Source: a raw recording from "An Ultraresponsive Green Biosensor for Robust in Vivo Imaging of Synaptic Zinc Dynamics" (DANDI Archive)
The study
Many cortical synapses release zinc with glutamate. The authors express hpGRISZ, a genetically encoded green sensor that brightens with extracellular (synaptic) zinc, by virus in neurons of mouse auditory cortex, and ask whether it can report sound-evoked zinc in vivo. They image before and after infusing the zinc chelator ZX1 or, as a control, artificial cerebrospinal fluid (ACSF).

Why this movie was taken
It is one ACSF control among several mice. Mouse SY0612 (female C57BL6/J, P73), right auditory cortex, wide-field, 470 nm excitation. Top row: before infusion, mean of 23 trials; bottom: after, 26 trials, begun 46 min after the top row's ended. Left: fluorescence, contrast set separately per row, so brightness cannot be compared between rows. Right: dF/F against the 1 s before the sound, shared scale (mid-grey none, white +0.6%, black -0.6%), from the middle half of trials at each pixel, smoothed, dim pixels damped. Broadband sound (6-64 kHz, 60 or 70 dB pooled, 100 ms) starts at 1.5 s in both rows. Clip 0 to 8.4 s, 85 frames about 0.1 s apart, each averaging two raw frames. No scale given. Bleaching, movement, stray light and blood flow are uncorrected; single trials cannot be seen.

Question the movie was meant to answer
Does fluorescence change after the sound, where and when, and does any change differ between before and after ACSF?

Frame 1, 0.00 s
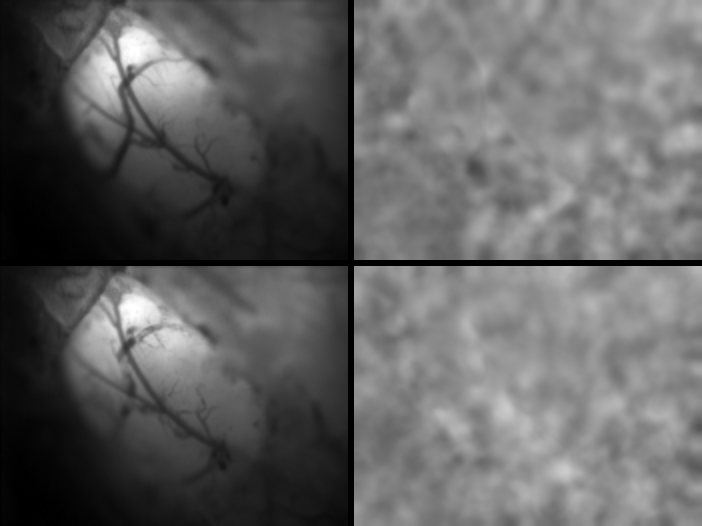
Auditory cortex is at rest here, 1.5 s before the sound. Its neurons carry hpGRISZ facing the extracellular space, where the sensor can meet zinc leaving synapses. In other work, many cortical glutamatergic terminals load zinc into vesicles through the transporter ZnT3 and release it with glutamate when they fire. A broadband sound should drive thalamic input and then local excitatory circuits, so any sound-evoked zinc should brighten the sensor over responsive cortex. ACSF contains no chelator, so it should leave such a response largely intact.

The bright oval is the exposed cortex, its glow a mix of sensor and tissue autofluorescence. Pial vessels cross it as dark branches because haemoglobin absorbs both excitation and emission light, so later changes in blood volume can also alter the signal.

Neither dF/F map shows an organised patch of activity, only patchy fluctuations near zero, as expected without a stimulus. Faint vessel outlines before infusion probably reflect pulsation or slight brain movement.

The vasculature has changed between sessions: after ACSF, one thick branch below the main fork has largely faded and the arching branch looks broken up. Those vessels may hold less blood, from compression, constriction or clotting, so local perfusion may differ between the two recordings.

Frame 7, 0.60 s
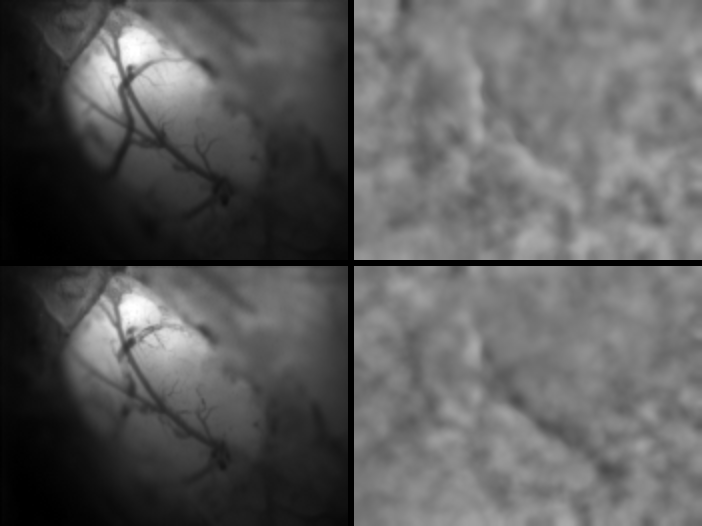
The auditory cortex is still in its pre-sound state: neither session develops a coherent patch of hpGRISZ brightening, so there is no sign of organised zinc release, and the patchy fluctuations change from moment to moment.

What does stand out is the vasculature. At this moment the main oblique pial vessel appears before infusion as a thin bright rim, and after ACSF as a dark line with a slightly brighter flank on its other side. Paired opposite edges fit a small sideways shift of the brain beneath the camera, probably from breathing or body movement, better than zinc release, which should spread through the tissue between vessels. A change in vessel calibre could contribute to the dark line. These outlines come and go within about 0.1 s and are incompletely averaged out across trials, so they set a caution for later: a sound-evoked signal confined to vessel borders should not be read as zinc.

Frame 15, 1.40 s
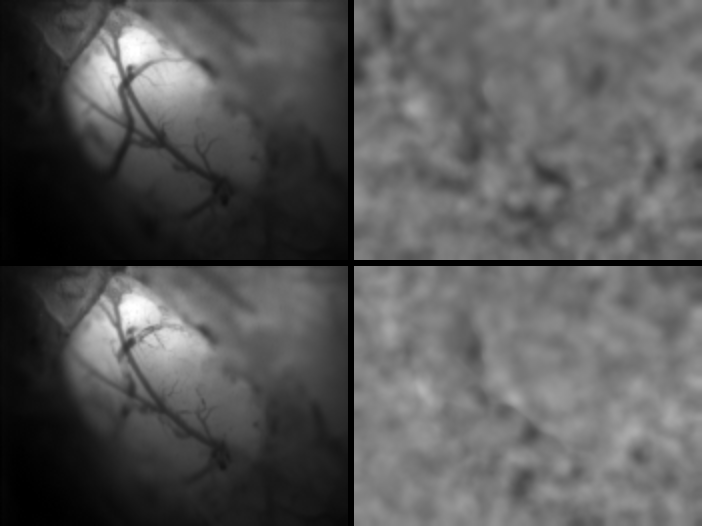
The auditory cortex reaches the end of its pre-sound period with no organised hpGRISZ response in either session. This gives the reference state: any zinc signal must stand out from these fluctuations by spreading coherently through the tissue between vessels and lasting over several frames.

The vessel outlines have kept coming and going since 0.6-0.7 s: they reappear with reversed polarity before infusion at 0.8 s and after ACSF at 1.1-1.3 s. After ACSF, the oblique pial vessel now has a thin bright edge on the side that was dark at 0.60 s, with darker patches on the opposite side. These reversals favour the brain shifting back and forth over a change in calibre, which would tend to alter both edges alike. Such shifts survive averaging without any sound, so a single outlined frame later need not be evoked.

Before infusion, the map has become slightly darker over the last two frames, by about 0.1%, with dark spots near the distal part of this vessel. Small movement, pulsating blood volume or bleaching could contribute. Since the sound has not started, this dimming cannot be evoked, and a similar-sized dip afterwards would mean little.

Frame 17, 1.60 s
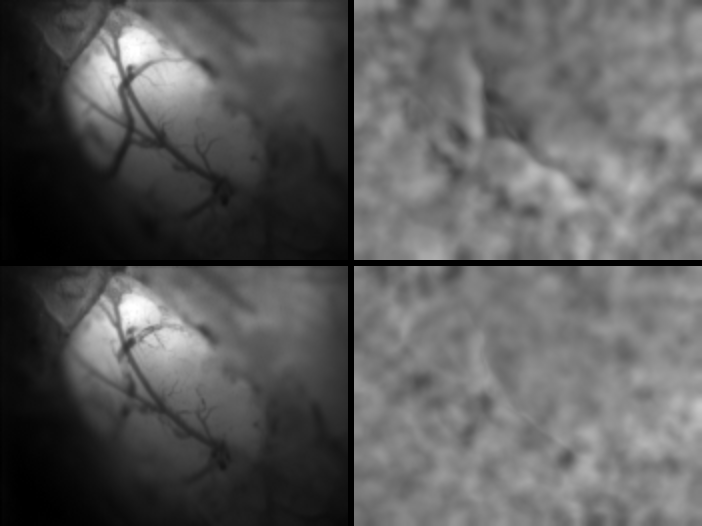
The cortex shifts slightly just after the sound begins, and neither session yet shows clear zinc release. Both maps lacked organised change as the sound started. One frame later, before infusion, the main pial vessels are outlined: brighter along one flank, darker along the opposite one, including the wedge between the two main branches.

Opposite changes across a vessel fit displacement of the brain under the camera. Mice can twitch and whisk within 67-100 ms of a sound (PMC13326863), so an evoked movement is possible. However, this shift is only about a third larger than those at 0.6 and 0.8 s, before any sound, and it has the same direction as the one at 0.60 s, so it may equally be leftover spontaneous movement. The brightening spreads a little into tissue beside the oblique vessel, so a small early hpGRISZ response could be mixed in. Vessel dilation is less likely this early: in anaesthetised mouse auditory cortex, blood-flow signals followed sound onset by about 1.2 s (PMC3714279).

After ACSF, only a thin bright vessel edge appears, much like the one before the sound. The difference between sessions therefore probably reflects less movement, not less zinc.

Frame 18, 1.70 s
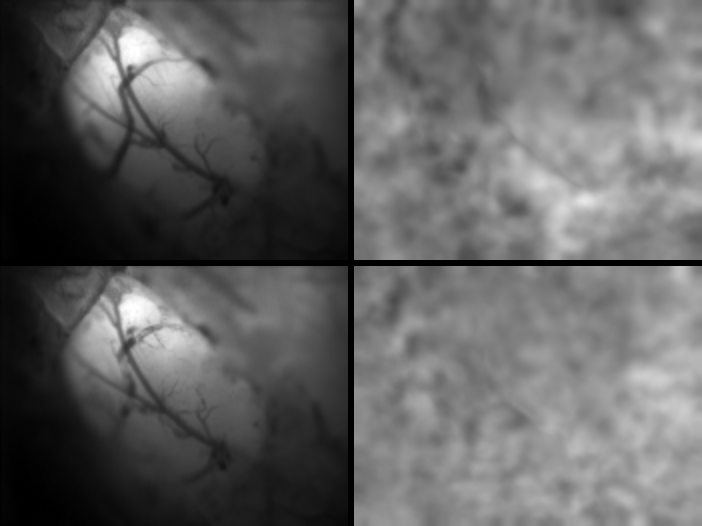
Auditory cortex before infusion may now be starting a zinc response. The paired bright and dark vessel edges have mostly collapsed to a thin dark line along the oblique vessel, yet the brightening beside its distal half has persisted, grown stronger and extended around the vessel's end. Spread into tissue as the movement signature fades, 0.1-0.2 s after sound onset, is what hpGRISZ would show if active glutamatergic terminals were releasing zinc.

The evidence is still weak. The brightest spot lies on the dark vascular knot, where a tiny shift gives a large dF/F, and comparable brightening appears beyond the exposed cortex, where stray light or noise is more likely than synaptic zinc.

After ACSF, the tissue lightens only faintly and diffusely, with no matching patch. My earlier attribution of the session difference to movement alone is now less secure; a weaker or later sensor response is possible, and persistence will be the test.

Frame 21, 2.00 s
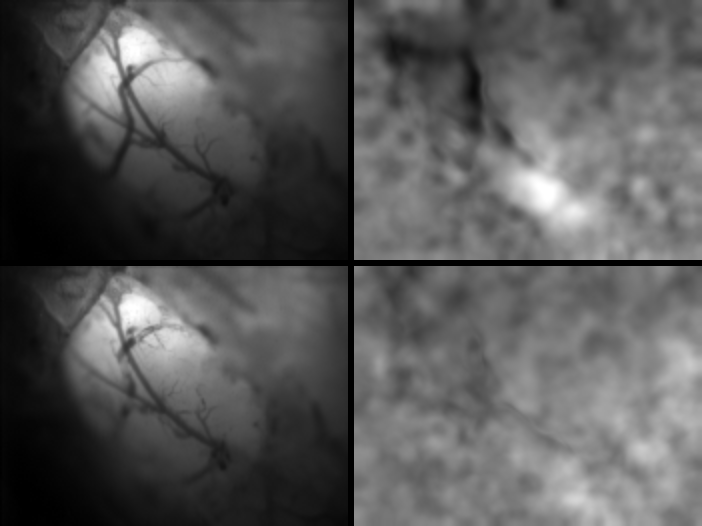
Auditory cortex before infusion now shows a localised sound-evoked response, most likely including hpGRISZ reporting zinc from active glutamatergic terminals. The brightening beside the distal oblique vessel is at its plateau, about 0.5%, by 1.8 s and holds its place through 2.0 s. Its peak now lies in tissue rather than on the vascular knot, where shifts of the size seen here could add only about 0.05%, so movement does not explain it. Activity-driven flavoprotein autofluorescence could still contribute, although in anaesthetised auditory cortex it appeared at 0.2-0.3 s and peaked near 0.6 s (PMC3714279), somewhat later than this rise.

A second, opposite response starts at about 1.9 s: the proximal vessel, the thick branch that is pale after ACSF, darkens together with vessel-free tissue beside it and above it, by about 0.3%. Dimming that fills tissue as well as vessel fits more absorbing blood, probably early vasodilation, better than movement.

After ACSF, cortex shows only weak lightening, about 0.1%, with no matching patch and little of this dimming. Without a chelator, this difference cannot be zinc removal by ZX1. Resting fluorescence at the patch site is nearly the same in both sessions, so loss of sensor is unlikely; altered perfusion or reduced excitability remain possible.

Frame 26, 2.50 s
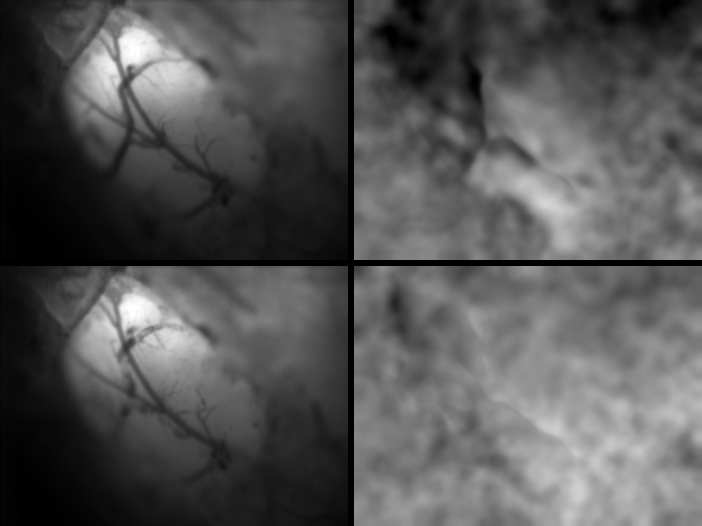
Before infusion, auditory cortex holds its response well beyond the 100 ms sound, then it starts to weaken. The patch beside the distal oblique vessel stays near 0.5% through 2.4 s and by 2.5 s has halved to a dimmer strip reaching toward the branch point. Lingering extracellular zinc and slow unbinding from hpGRISZ could explain the persistence, and zinc clearance the decline, but halving within one frame is abrupt for clearance alone; absorption by blood or a small movement may add to it.

The vascular response meanwhile reaches its floor. Vessel-free cortex above and beside the proximal vessel has dimmed to about -0.3 to -0.4% since 2.1 s and stays there, along with the vessel. A dip this broad and smooth fits increased blood volume, as fluorescence from inert GFP also changes with sensory-driven blood flow (PMC12119086). Slight displacement is mixed in, because a bright flank appears beside the oblique vessel. Dimming also deepens outside the exposed cortex, where tissue fluorescence or its overlying blood may contribute.

After ACSF, cortex brightens only weakly and diffusely, still without a matching patch, and the vascular dimming is nearly absent apart from a dark spot at the window's margin. The thin bright vessel edge fits slight movement.

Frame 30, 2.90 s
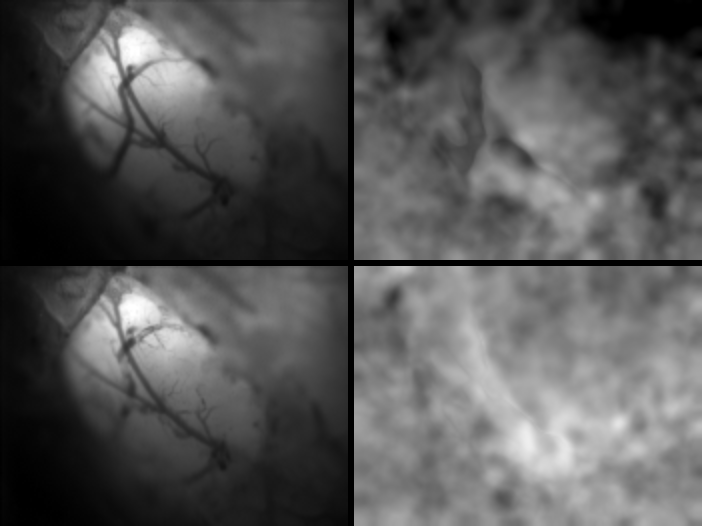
After ACSF, auditory cortex now develops a localised brightening, more than a second after the sound. From 2.6 s it builds around the distal end of the oblique vessel, rising from about 0.2 to nearly 0.4% by 2.9 s, and overlaps the distal part of the earlier pre-infusion patch. My description of this session as having no matching patch therefore no longer holds; the difference may partly be one of timing.

Late hpGRISZ signal is possible, but zinc released by a 100 ms sound should rise sooner. By 2.9 s the brightening also fills a broad band along the vessel itself, without a dark partner edge. This fits less absorbing blood in the vessel better than sideways movement, though a focus change is possible.

Before infusion, the patch persists but is weaker at 2.9 s than at 2.5 s. Dimming in the rest of the exposed cortex has already passed its floor and is easing, so zinc clearance explains this decline better than rising blood absorption, unless blood behaves differently at the patch. The proximal vessel almost loses its dark outline at 2.7 s, regains it at 2.8 s, then darkens across much of its width; such flicker on the slower dip is probably movement.

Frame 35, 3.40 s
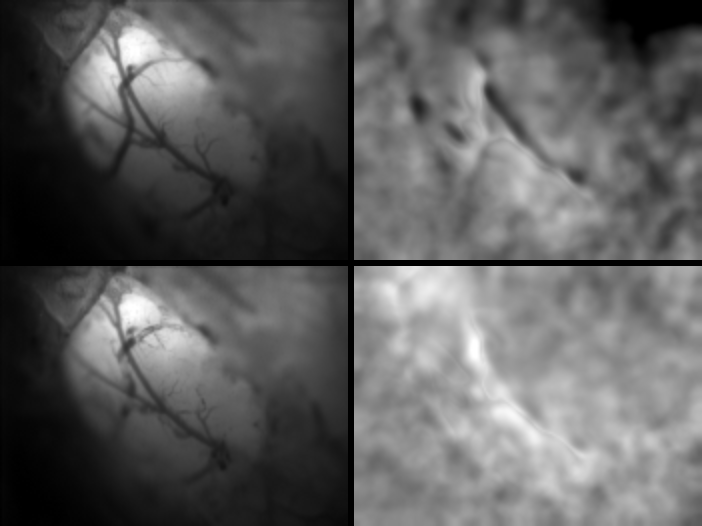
Before infusion, auditory cortex keeps a weak residue of its response, about 0.15-0.2% beside the distal oblique vessel and a third of its peak, level throughout 3.0-3.4 s but patchier from 3.2 s. Lingering zinc on hpGRISZ could produce it, although blood absorption also affects its size.

The vascular response recovers at the same time. Vessel-free cortex that had dimmed by 0.3-0.4% climbs back smoothly and is nearly at baseline by 3.4 s, about two seconds after the sound. This gradual return supports a passing rise in blood volume. The brain also shifts on top of it: the proximal vessel, dark through 3.2 s, loses contrast at 3.3 s and is bright by 3.4 s, while the oblique vessel gains paired dark and bright flanks, too abruptly for blood volume alone.

After ACSF, the distal brightening persists at about 0.3%, but neighbouring tissue has brightened too, so it no longer stands out as a patch. The strongest signal now runs along the oblique vessel and, by 3.4 s, its proximal end. Less absorbing blood would explain a bright vessel and a broad brightening together; brightening beyond the exposed cortex suggests that movement or stray light contributes. A late zinc signal is neither shown nor excluded.

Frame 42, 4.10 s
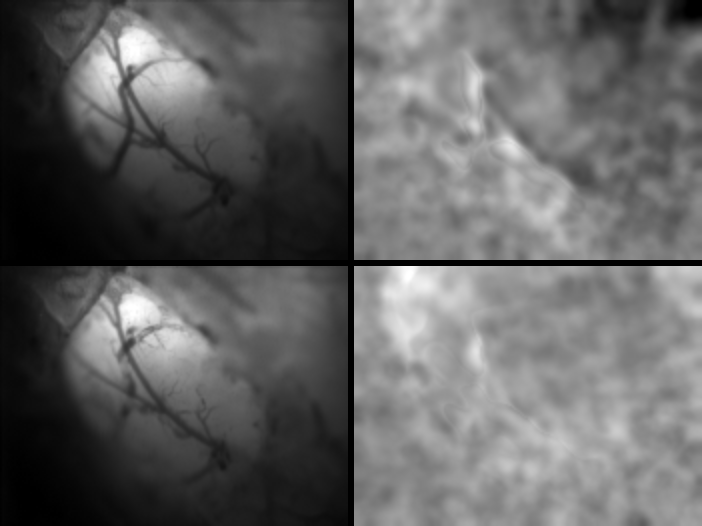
Before infusion, auditory cortex still carries a weak, fluctuating brightening beside the distal oblique vessel, about 0.15-0.25%, more than two seconds after the sound. The patch is clearest in tissue at 3.6 s, when the vessel's dark flank has almost vanished, so paired-edge movement cannot easily explain all of it. Residual zinc on hpGRISZ is possible, but a late fall in blood volume, unmasking fluorescence, would also brighten tissue.

The proximal vessel stays bright throughout while vessel-free cortex sits near baseline, which fits either less absorbing blood in that vessel or a sustained brain displacement. On top of this, the oblique vessel's dark flank disappears and returns by 3.9 s, when brightening hugs its opposite edge; that part is probably movement.

After ACSF, the vessel band fades by 3.6 s, partly returns at 3.9 s and shrinks to a proximal spot by 4.1 s. Distal tissue declines slowly from about 0.3 to 0.2%, so it now matches the pre-infusion residue in size, but much of the surrounding field is also about 0.1% up. The strongest brightening lies beyond the exposed cortex, so this session offers little support for sustained zinc.

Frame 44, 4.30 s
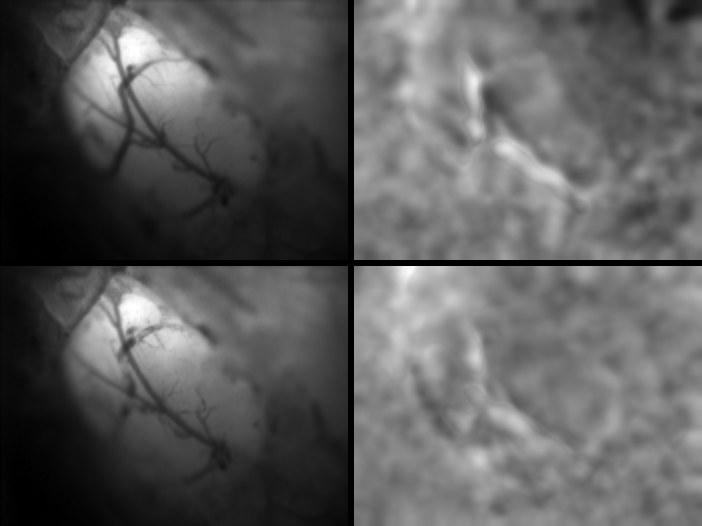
Before infusion, auditory cortex shows a signal that mainly follows the vasculature, although the tissue beside the distal oblique vessel is still about 0.17% above its pre-sound level, as at 4.1 s. The residue is now hard to see because the vessel edges outshine it, not because it has vanished, so a slow tail of zinc on hpGRISZ or of altered blood volume remains possible.

The brain probably shifts at 4.2 s, when the oblique vessel gains a strong dark flank opposite a bright one. By 4.3 s the dark flank has mostly faded distally, yet a compact bright band remains on or just beside the vessel. Less absorbing blood, perhaps from late vessel narrowing, could contribute beneath the movement, but these frames cannot isolate it.

After ACSF, the brightening along the vessel lengthens again, with a new segment midway along the oblique vessel, while the distal tissue falls toward baseline. The segment's similar position in both sessions suggests a shared vascular or mechanical source; neither map now shows convincing zinc.

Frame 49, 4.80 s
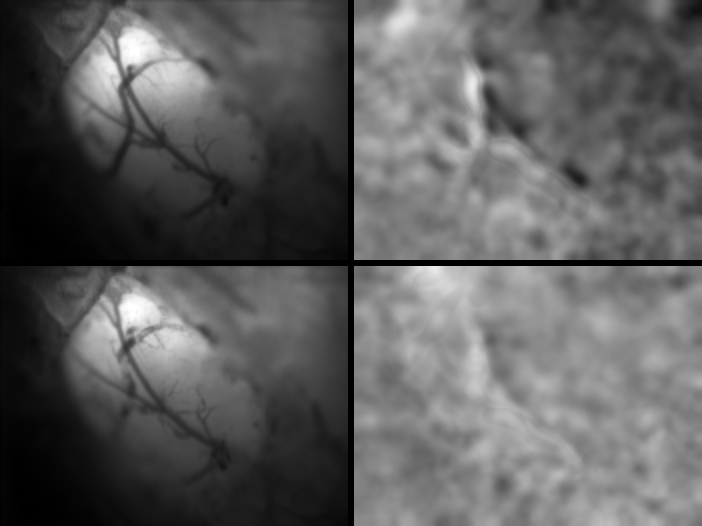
Before infusion, auditory cortex finally loses its residual brightening: tissue beside the distal oblique vessel drops from about 0.17% to near baseline between 4.3 and 4.5 s and stays there, some three seconds after the sound. Zinc clearance could end this way, though a weak tail of blood recovery would too. The brain meanwhile shifts beneath the camera. The bright band along the oblique vessel thins by 4.4 s and is weak by 4.8 s, while a dark flank builds on its far side from 4.6 s, ending in a strong dark spot near the distal part. The proximal vessel stays bright with a dark partner edge. Tissue past the dark flank also dims slightly. Outside the exposed cortex the earlier dimming has lightened by about half since 3.3 s; bleaching would not reverse, so blood, stray light or movement is more likely there, not zinc.

After ACSF, the segment on the oblique vessel is almost gone within 0.1 s, too abruptly for a vessel to refill, so the late narrowing I suggested at 4.30 s is unlikely to explain that segment. By 4.7-4.8 s the whole field lightens faintly, inside and outside cortex, and vessel edges reappear. Without a focus in responsive tissue, this points to light level or movement, not hpGRISZ.

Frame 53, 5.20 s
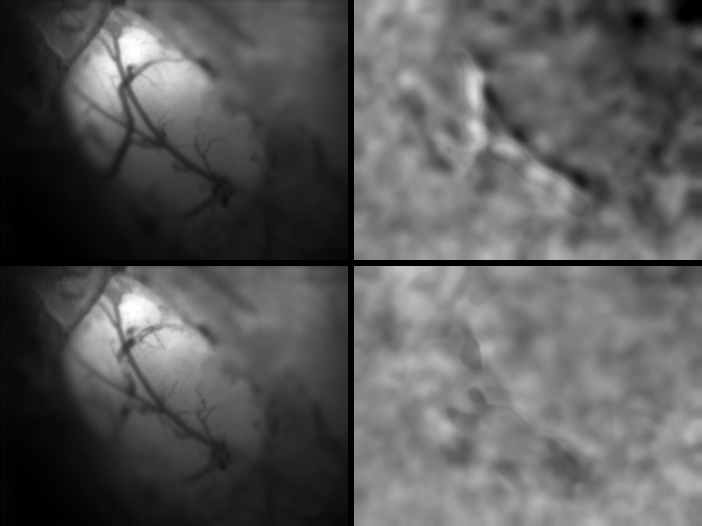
Before infusion, the brain moves back toward its resting position and then away again, with no new hpGRISZ response. The paired bright and dark flanks of the main vessels shrink to thin outlines by 5.0 s, stay weak at 5.1 s and return abruptly at 5.2 s along both the proximal and oblique vessels. The bright band beside the distal oblique vessel has a dark partner, unlike the tissue-centred patch at 2.0 s, so it is not good evidence for renewed zinc. I called this shift gradual at 4.80 s; intermittent jumps, perhaps breathing left over after averaging, fit better. Dimming outside the exposed cortex outlasts the collapse of the flanks, so it probably has a separate cause. It had partly recovered by 4.5 s and is deepening again, so slow blood-volume swings or stray light fit better than bleaching.

After ACSF, the faint lightening subsides, a proximal vessel spot fades after 4.9 s, and by 5.2 s small dark patches lie on the proximal vessels and near the distal end. So quick a reversal suggests motion, a focus change or a blood pulse rather than zinc loss, but the patches occupy only one frame.

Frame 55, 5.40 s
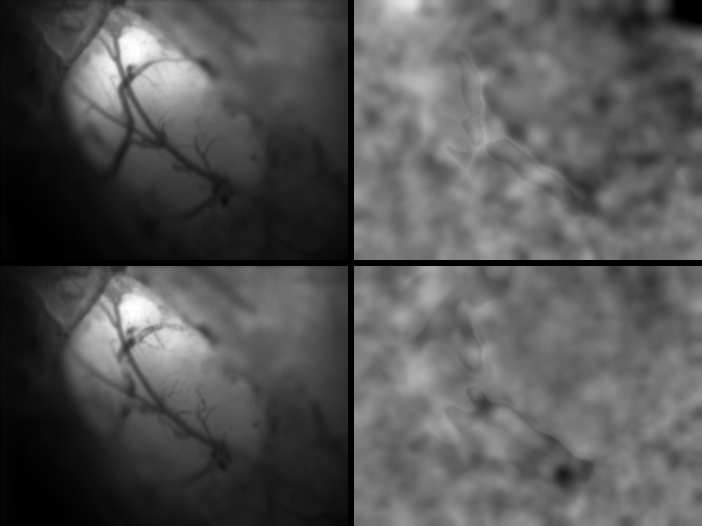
Before infusion, the brain settles back toward its resting position within about 0.2 s, again without a new hpGRISZ response. The dark flank of the oblique vessel largely fades by 5.3 s while its bright band persists. By 5.4 s that band has also collapsed to thin outlines, with a weak bright remnant and a dark patch near the distal end. Because the two flanks fade at different times, a single sideways shift does not explain everything; a focus change or a brief change in absorbing blood may be mixed in. The band's rapid loss still argues against lingering zinc.

After ACSF, the distal dimming I called a one-frame event at 5.20 s persists, and by 5.4 s it condenses into a dark spot beside the vascular knot, with another at the branch point. Without a clear bright partner, more absorbing blood becomes plausible, though small movement across these high-contrast vessels remains possible. Zinc falling below baseline is less likely, since the dimming sits at vessels rather than spreading through tissue.

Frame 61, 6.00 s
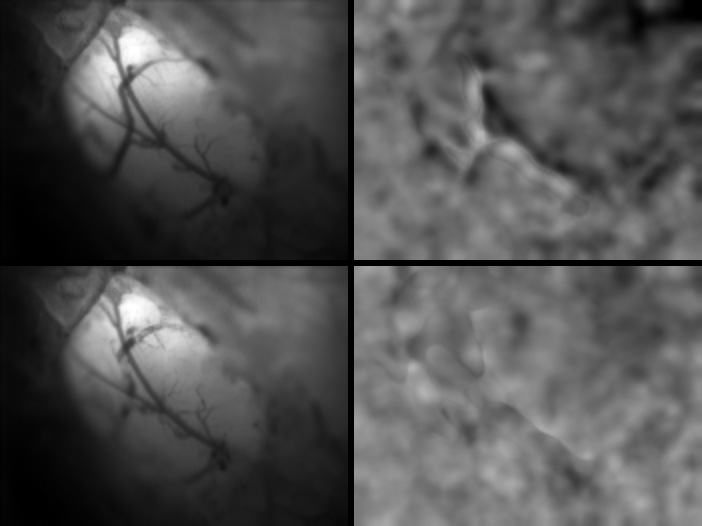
Before infusion, the brain shifts again beneath the camera and this time stays displaced, still without a renewed hpGRISZ response. The vessels are only thin outlines at 5.5 s. At 5.6 s a dark flank returns along the outer side of the oblique vessel, opposite a bright band, and the pair persists through 6.0 s with varying strength. The same polarity as at 4.8 and 5.2 s suggests the brain repeatedly moves the same way. Lasting about 0.4 s, this looks less like a leftover single breath, as I proposed at 5.20 s, and more like a slower body or postural movement.

Tissue beside the distal vessel darkens in part at 5.8 s, brightens at 5.9 s and largely loses that brightening by 6.0 s, too fleeting for zinc accumulating and clearing.

After ACSF, the dark distal spot fades at 5.5 s but the distal vessel and nearby tissue darken again at 5.7 and 5.9 s, by roughly 0.1-0.15%. Darkening that keeps returning to this vascular territory leaves more absorbing blood a real possibility. Vessel flanks stay thin in typical trials, but the vessels shift clearly, relative to the window's surroundings, in the average of all trials. A few ACSF trials therefore probably contain larger movements.

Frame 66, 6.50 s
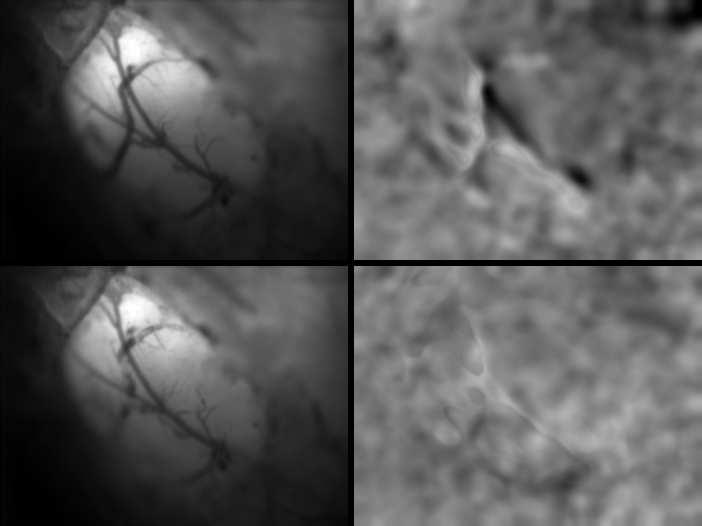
Before infusion, the brain partly relaxes and is then displaced again, with no convincing new hpGRISZ response. The bright band on the oblique vessel fades by 6.2 s, while a dark flank remains opposite it. The full pair returns by 6.4 s and ends at 6.5 s with a strong dark spot near the distal part. The polarity matches earlier shifts, so intermittent movement on top of a slower displacement fits better than the steady one I described at 6.00 s. At 6.4 s brightening spreads into tissue around the distal vessel, where the early response lay, but within 0.1 s it draws back toward the vessel, too quickly for zinc clearance.

After ACSF, the brain also shifts, in the opposite direction: at 6.1-6.2 s the oblique vessel is bright on its outer side and dark on the inner side, with a dark distal spot, and this largely disappears by 6.4 s. Opposite, differently timed shifts nearly five seconds after the sound suggest incompletely averaged spontaneous movement rather than a stereotyped sound-evoked one.

